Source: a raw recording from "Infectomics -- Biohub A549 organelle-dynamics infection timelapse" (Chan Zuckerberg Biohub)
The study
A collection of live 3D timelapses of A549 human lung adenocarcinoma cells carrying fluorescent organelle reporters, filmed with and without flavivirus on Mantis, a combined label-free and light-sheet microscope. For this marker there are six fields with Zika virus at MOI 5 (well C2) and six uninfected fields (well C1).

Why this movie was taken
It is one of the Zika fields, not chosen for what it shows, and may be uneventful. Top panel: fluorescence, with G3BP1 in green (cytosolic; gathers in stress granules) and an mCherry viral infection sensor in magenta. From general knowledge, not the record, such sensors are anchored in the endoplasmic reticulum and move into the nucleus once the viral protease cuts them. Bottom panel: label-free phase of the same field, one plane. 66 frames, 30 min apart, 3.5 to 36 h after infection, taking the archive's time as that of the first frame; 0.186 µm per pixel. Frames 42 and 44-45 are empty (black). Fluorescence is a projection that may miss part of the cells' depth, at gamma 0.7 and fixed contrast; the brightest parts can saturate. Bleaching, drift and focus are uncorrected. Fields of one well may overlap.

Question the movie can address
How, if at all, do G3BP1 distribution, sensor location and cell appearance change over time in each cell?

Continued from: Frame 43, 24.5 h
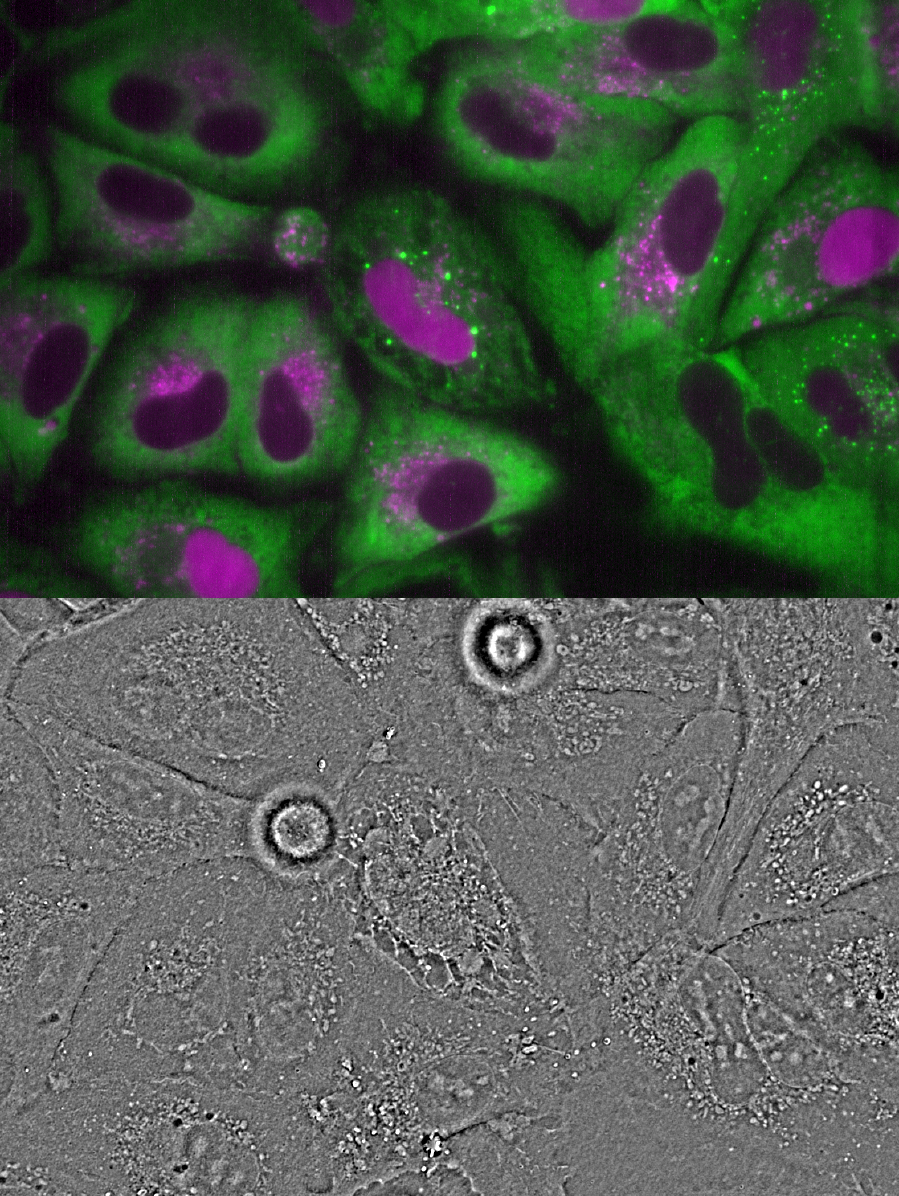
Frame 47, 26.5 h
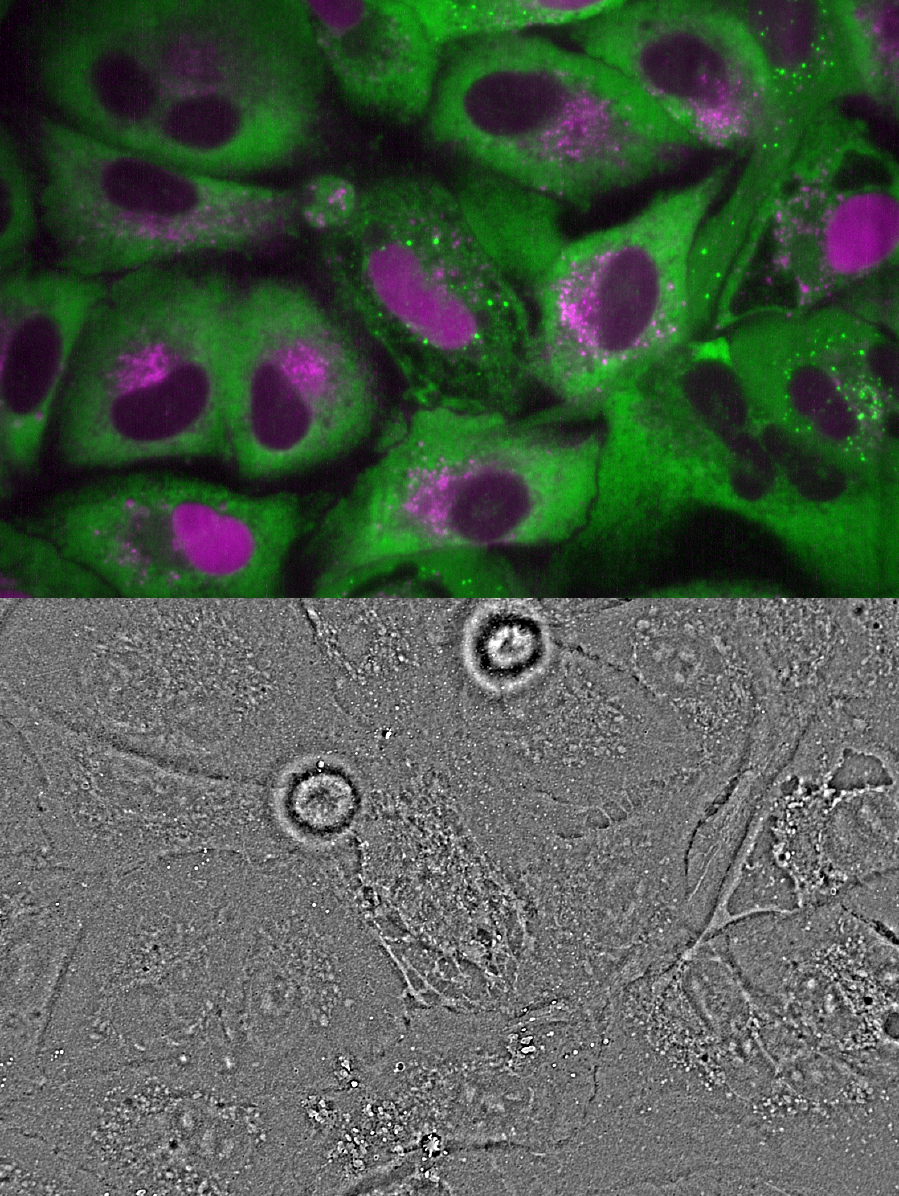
Another mCherry-rich cell, at the right edge, now vacuolates. At 24.5 h its cytoplasm is largely continuous, but by 26.5 h large G3BP1-free compartments, clear and rimmed by thin cytoplasm in phase, surround a shrinking granular core. Some edge spaces could be gaps left by retraction. It resembles the first responder, whose marginal vacuoles extend further and leave G3BP1 in thin strands, and the mCherry-rich cell that vacuolated at the lower edge from 17 h. Three cells pairing a bright nuclear sensor with vacuolation strengthen the case for infection, with ER swelling a likely cause. Yet this cell shows no clear stress granules, so vacuolation does not require them; infected cells may suppress the response. The mCherry-rich lower-left cell keeps its G3BP1-poor juxtanuclear zone without comparable vacuoles.

The third responder keeps its foci, but the first and second hold fewer bright ones, which suggests slow disassembly. A granule-bearing cell at the lower edge has several; it may be the vacuolated cell coming back into view.

Sensor-poor-nucleus cells stay mobile: the lower-centre cell pushes a ruffled lamella against the invader, whose nucleus refolds from an hourglass into several lobes.

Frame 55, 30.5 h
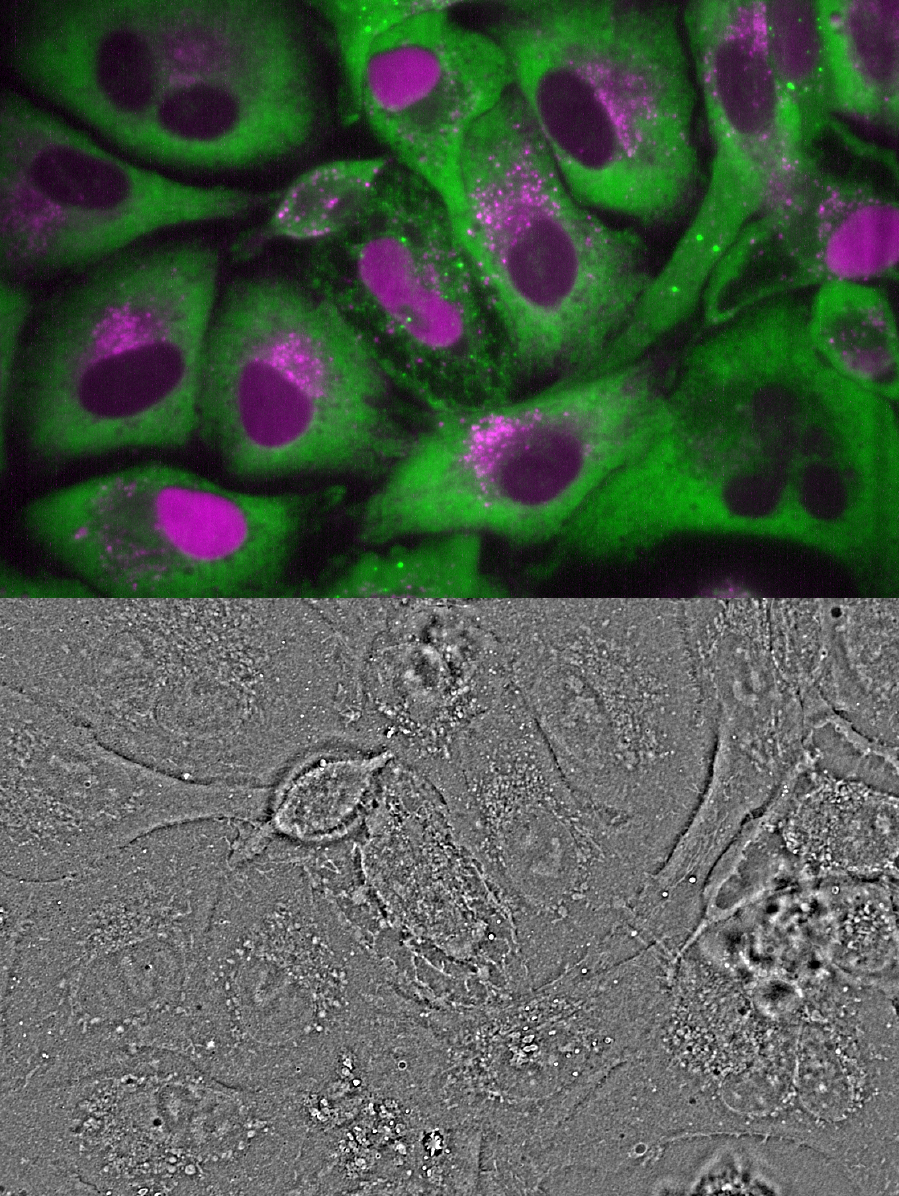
The third stress-granule responder dies. Its G3BP1 granules persist until 27.5 h, but by 28.0 h they have disappeared, its nucleus has shrunk and its body has contracted into lobes, with a coarse, blebbing mass in phase. Its fluorescence then fades from view, suggesting apoptosis with later membrane leakage, though lifting from the imaged depth could contribute. Its nuclear mCherry never became strong, so death here does not require a bright sensor report. The invader spreads into the vacated area, its nucleus still lobed.

Two more nuclei gain mCherry. A cell moving in at the upper centre more than doubles its nuclear signal between 27.0 and 30.5 h, without granules or obvious vacuoles. Of the two daughters below the sphere, the right-hand one nearly doubles over the same hours, most clearly after 28.5 h, while its sister's nucleus does not rise. Both changes fit newly started protease activity, many hours after the first cells, as expected if infection spreads or advances at different rates.

The first responder survives with vacuolated margins and sparser granules, which suggests partial disassembly while its cytosol stays dim. The sphere elongates into a spindle again, perhaps pulled by its neighbours.

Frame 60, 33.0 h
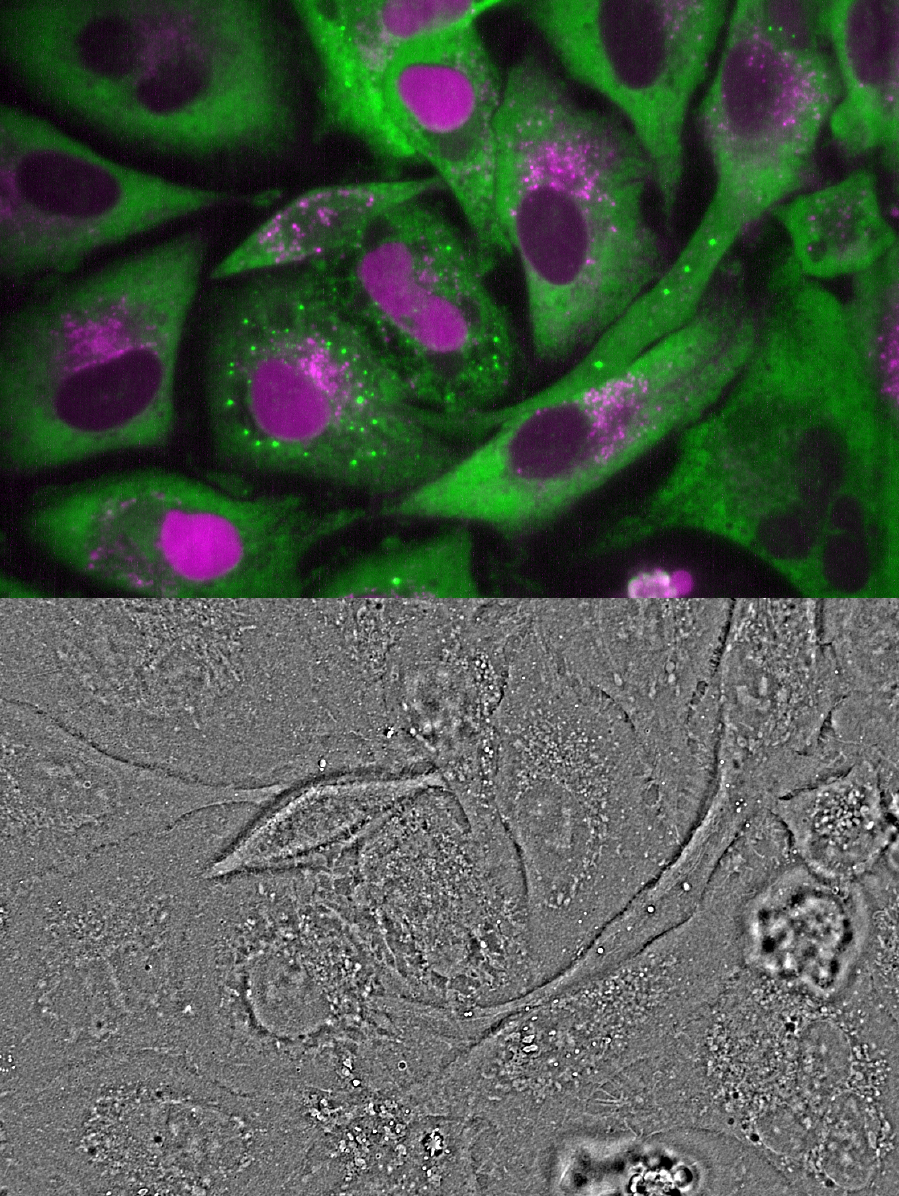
The right-hand daughter below the former sphere now links all three reports in one cell: its nuclear mCherry keeps rising, rounded G3BP1-free spaces ring its cytoplasm by 32.5 h, and by 33.0 h those have largely closed and dozens of G3BP1 granules appear. Its sister shows none of this. The order fits viral protease activity, then ER or membrane swelling, then stalled translation, with granules following the start of the sensor rise by about four hours, as in the first responder. The abrupt loss of vacuoles might mean osmotic or membrane stress helped trigger the granules. The first responder's vacuoles also shrink by 33.0 h, giving it a more continuous cytoplasm that still holds granules.

The upper-centre nucleus keeps gaining mCherry without granules, so the sequence is not obligatory. An mCherry-rich, blebbing body comes into view at the lower edge from 30.5 to 31.0 h, refractile in phase, probably another dead cell. The vacuolated cell at the right edge loses its bright nucleus from view by 31.0 h, through collapse or leaving the field.

The lower-centre cell, still poor in nuclear mCherry, swings its sensor cluster around its nucleus by 32.5 h and extends the same way, probably repolarising into the freed space.

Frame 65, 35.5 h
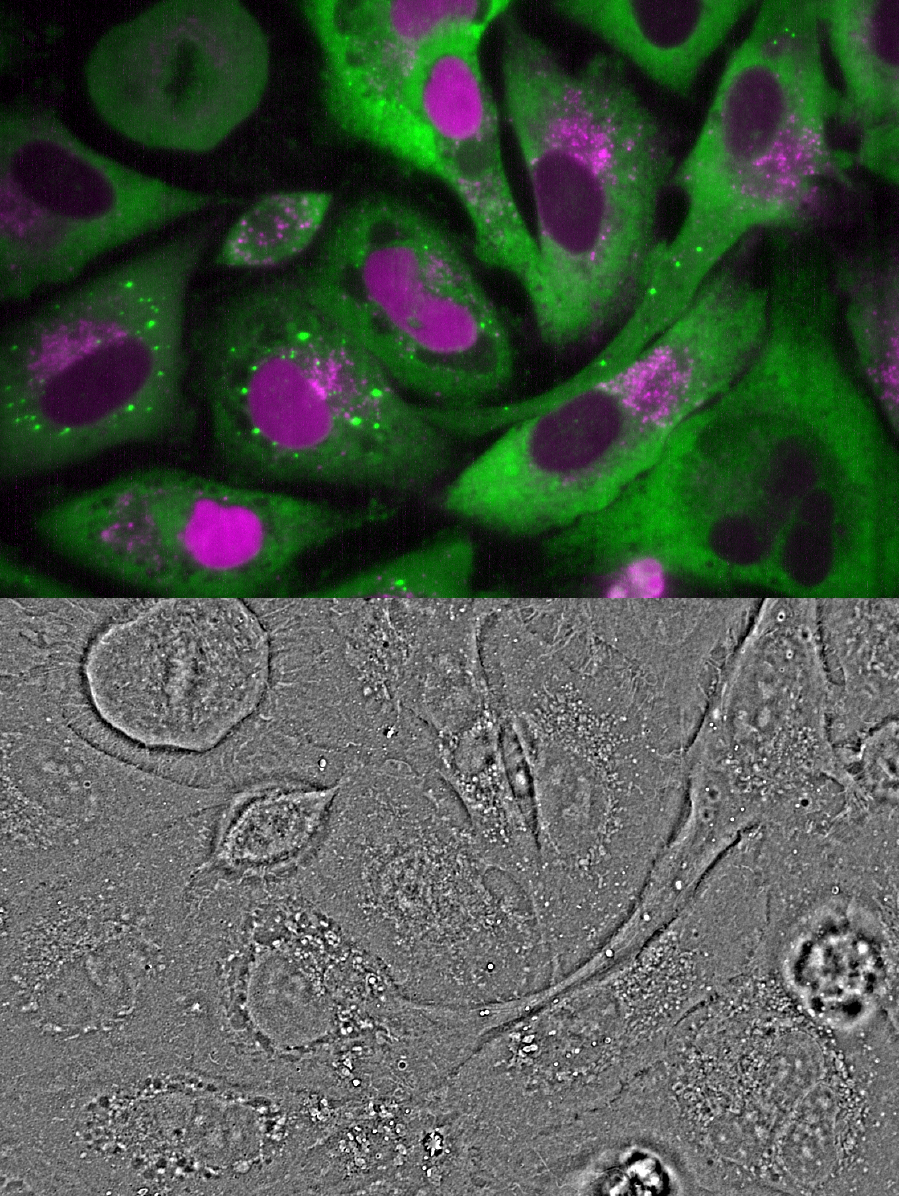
Stress responses resolve in one cell as they begin in another. In the first responder, the remaining granules thin from 33.5 h and are nearly gone by 35.5 h, while diffuse G3BP1 refills the cytosol around a few remaining vacuoles. That fits disassembly with some return of translation, or viral suppression of granules, because its nuclear mCherry stays strong. In hepatitis C infection, granules can assemble and dissolve repeatedly. The right-hand daughter instead keeps its response, its many small granules giving way to fewer, larger ones, probably through fusion, while its nuclear mCherry levels off. Its sister forms granules by 35.0 h without visible vacuoles or a clear nuclear mCherry rise, so the sequence sensor, vacuoles, granules is not general.

The upper-left cell, which has carried two nuclei since its sisters merged near 6.5 h, rounds up at 34.5 h. By 35.0 h its chromosomes form one plate, still unseparated at 35.5 h. So a cell left binucleate by an apparent failed furrow re-enters mitosis and gathers both chromosome sets on one spindle. The mCherry-rich lower-left cell acquires a notched nucleus and a rim of small vesicles in phase, perhaps early vacuolation, while its G3BP1 stays diffuse.

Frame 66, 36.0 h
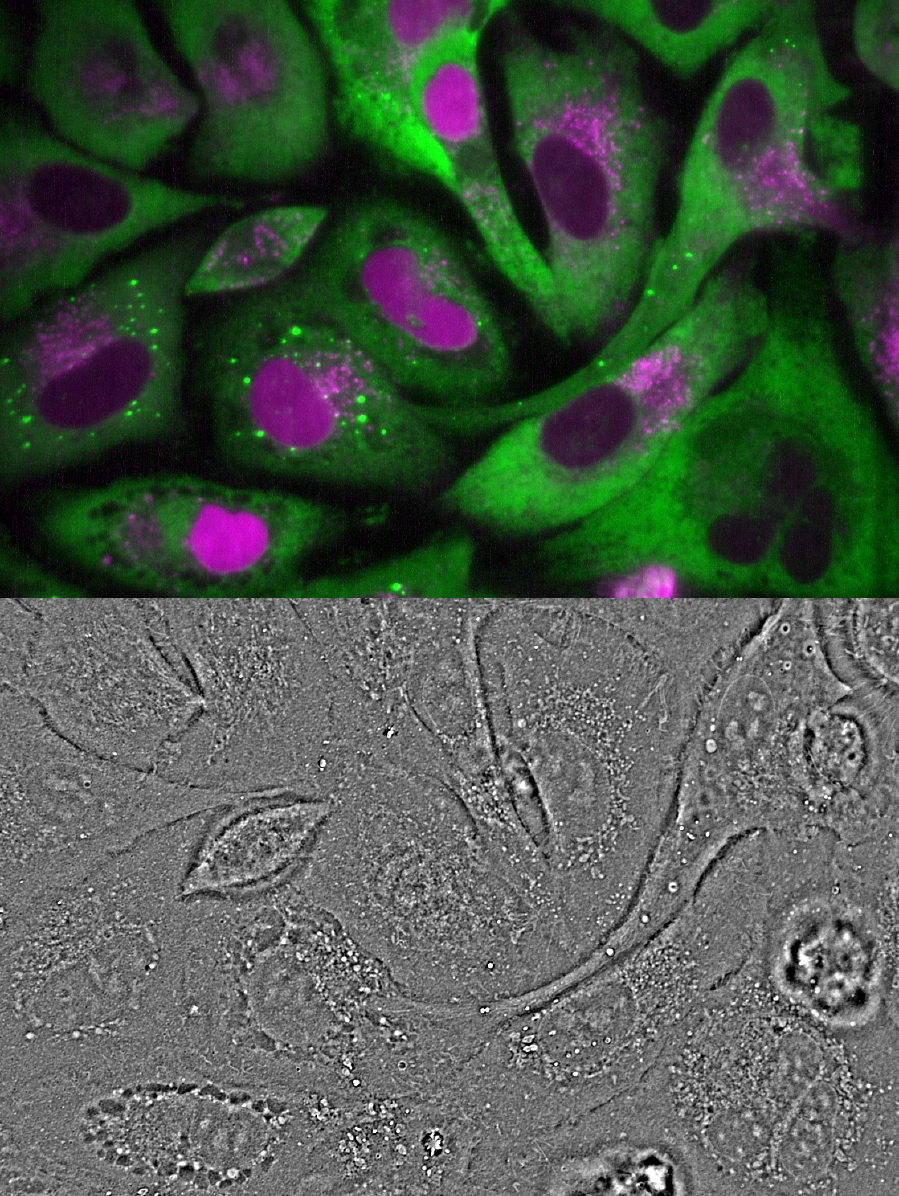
Vacuolation now becomes clear in the mCherry-rich lower-left cell. The small vesicles along its margin enlarge within 30 min into a row of rounded compartments in phase, matched by G3BP1-free holes at the cell's edge. Its nuclear mCherry stays strong and its G3BP1 forms no granules. This adds support for infection with membrane swelling, probably of the ER, that does not need a granule response.

The first responder moves the other way: the spaces beside its lobed nucleus shrink and G3BP1 refills them, so its vacuoles appear reversible although the sensor report persists. The two daughters below the former sphere both keep their granules, and only the right-hand one has a bright nucleus, so stress and sensor signals remain uncoupled.

The upper-left cell completes a bipolar division, and its daughters are already flattening side by side. The diffuse mCherry at their centres may be sensor regathering around or over re-forming nuclei, so it is not evidence of cleavage. Even at 36 h, exposure has not stopped division across the sheet.

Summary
Zika translates its genome at the ER, and its protease should release the sensor's mCherry into nuclei; stalled translation should condense G3BP1 into granules. At 3.5 h, nuclei are mCherry-poor and G3BP1 is diffuse. Until about 14 h the cells mainly divide, migrate and close a gap, but from about 11 h nuclear mCherry climbs in a subset. By 18 h it has roughly tripled in the first granule responder and nearly quadrupled in the lower-left cell. The lower-left nucleus reaches about six times its starting level by 36 h, while others begin to rise only after 27 h. Many nuclei never rise.

Granules appear in the first responder at 15.0–15.5 h, in a second cell by 17.5 h, in a third (the granular, vacuole-bearing cell present from the start) by 22 h, and in two daughters at 33 and 35 h. Vacuoles develop in some mCherry-rich cells, from 17–18 h at the lower edge to 36 h at the lower left. One mCherry-rich cell dies near 21 h, the third responder near 28 h, and another mCherry-rich body appears, already blebbing, near 31 h. The first responder loses its granules and most of its vacuoles by 36 h, while other cells remain diffuse, mCherry-poor and able to divide.

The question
Largely answered cell by cell. G3BP1 changes from diffuse to granular in a minority of cells, asynchronously (15.0–15.5, 17.5, 22, 33 and 35 h), and can become diffuse again (33.5–36 h). Nuclear mCherry rises over hours in some cells (from 11 h; the right-hand daughter and the upper-centre cell after 27 h) and stays low in many. Vacuolation occurs mainly in mCherry-rich cells (18, 24.5, 26.5, 32.5 and 36 h). The reports overlap without tracking each other: some bright nuclei never show granules, and some granule-bearing cells have dim nuclei.

In three uninfected fields, none of 70 tracked nuclei doubled its mCherry, against 6 of 23 tracks here, and no comparable granules were seen in the frames viewed; another field of the Zika well shows bright nuclei, granules and dead cells. With a similar reporter, dengue-infected cells gain nuclear signal from about 8 h and uninfected cells do not (PMC9640912). The sensor rise and granules therefore go with infection, as far as one well of each can show. Without a viral stain, infection of any single cell remains inferred, and cells leaving the field and unequal sensor expression limit tracking.

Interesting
First, where a nuclear rise and granules both occur and can be timed, the rise comes first by four to five hours: 11 then 15–15.5 h, about 12.5–13 then 17.5 h, and 28.5–29 then 33 h. Viral protein or double-stranded RNA may need to pass a threshold before translation stalls. I am confident of the order but not of a fixed delay, with three cells. Against a rule, the lower-left cell never forms granules, and the right-hand daughter's sister forms them with no clear sensor rise, through unequal virus, unequal sensor or inherited stress sensitivity. Double-stranded RNA staining after lineage tracking, and PKR knockout, would test it.

Second, granules and vacuoles recede in the first responder while its nuclear mCherry stays strong (33–36 h). Translation may recover, or the virus may suppress granules; released mCherry may also simply persist after protease activity ends. I am confident of the reversal, not its cause. Puromycin labelling, phospho-eIF2α and an ER marker could separate these.

Third, the upper-left cell arises when two sisters merge near 6.5 h, keeps two nuclei for 28 h, then forms one plate and divides in two (35–36 h). It probably pooled both genomes on one spindle with clustered centrosomes. I am fairly confident of the continuity, less of the furrow regression, since projection hides membranes. Nothing ties this to the virus: its nuclei stay mCherry-poor. DNA and centrosome markers in infected and control cells would decide.

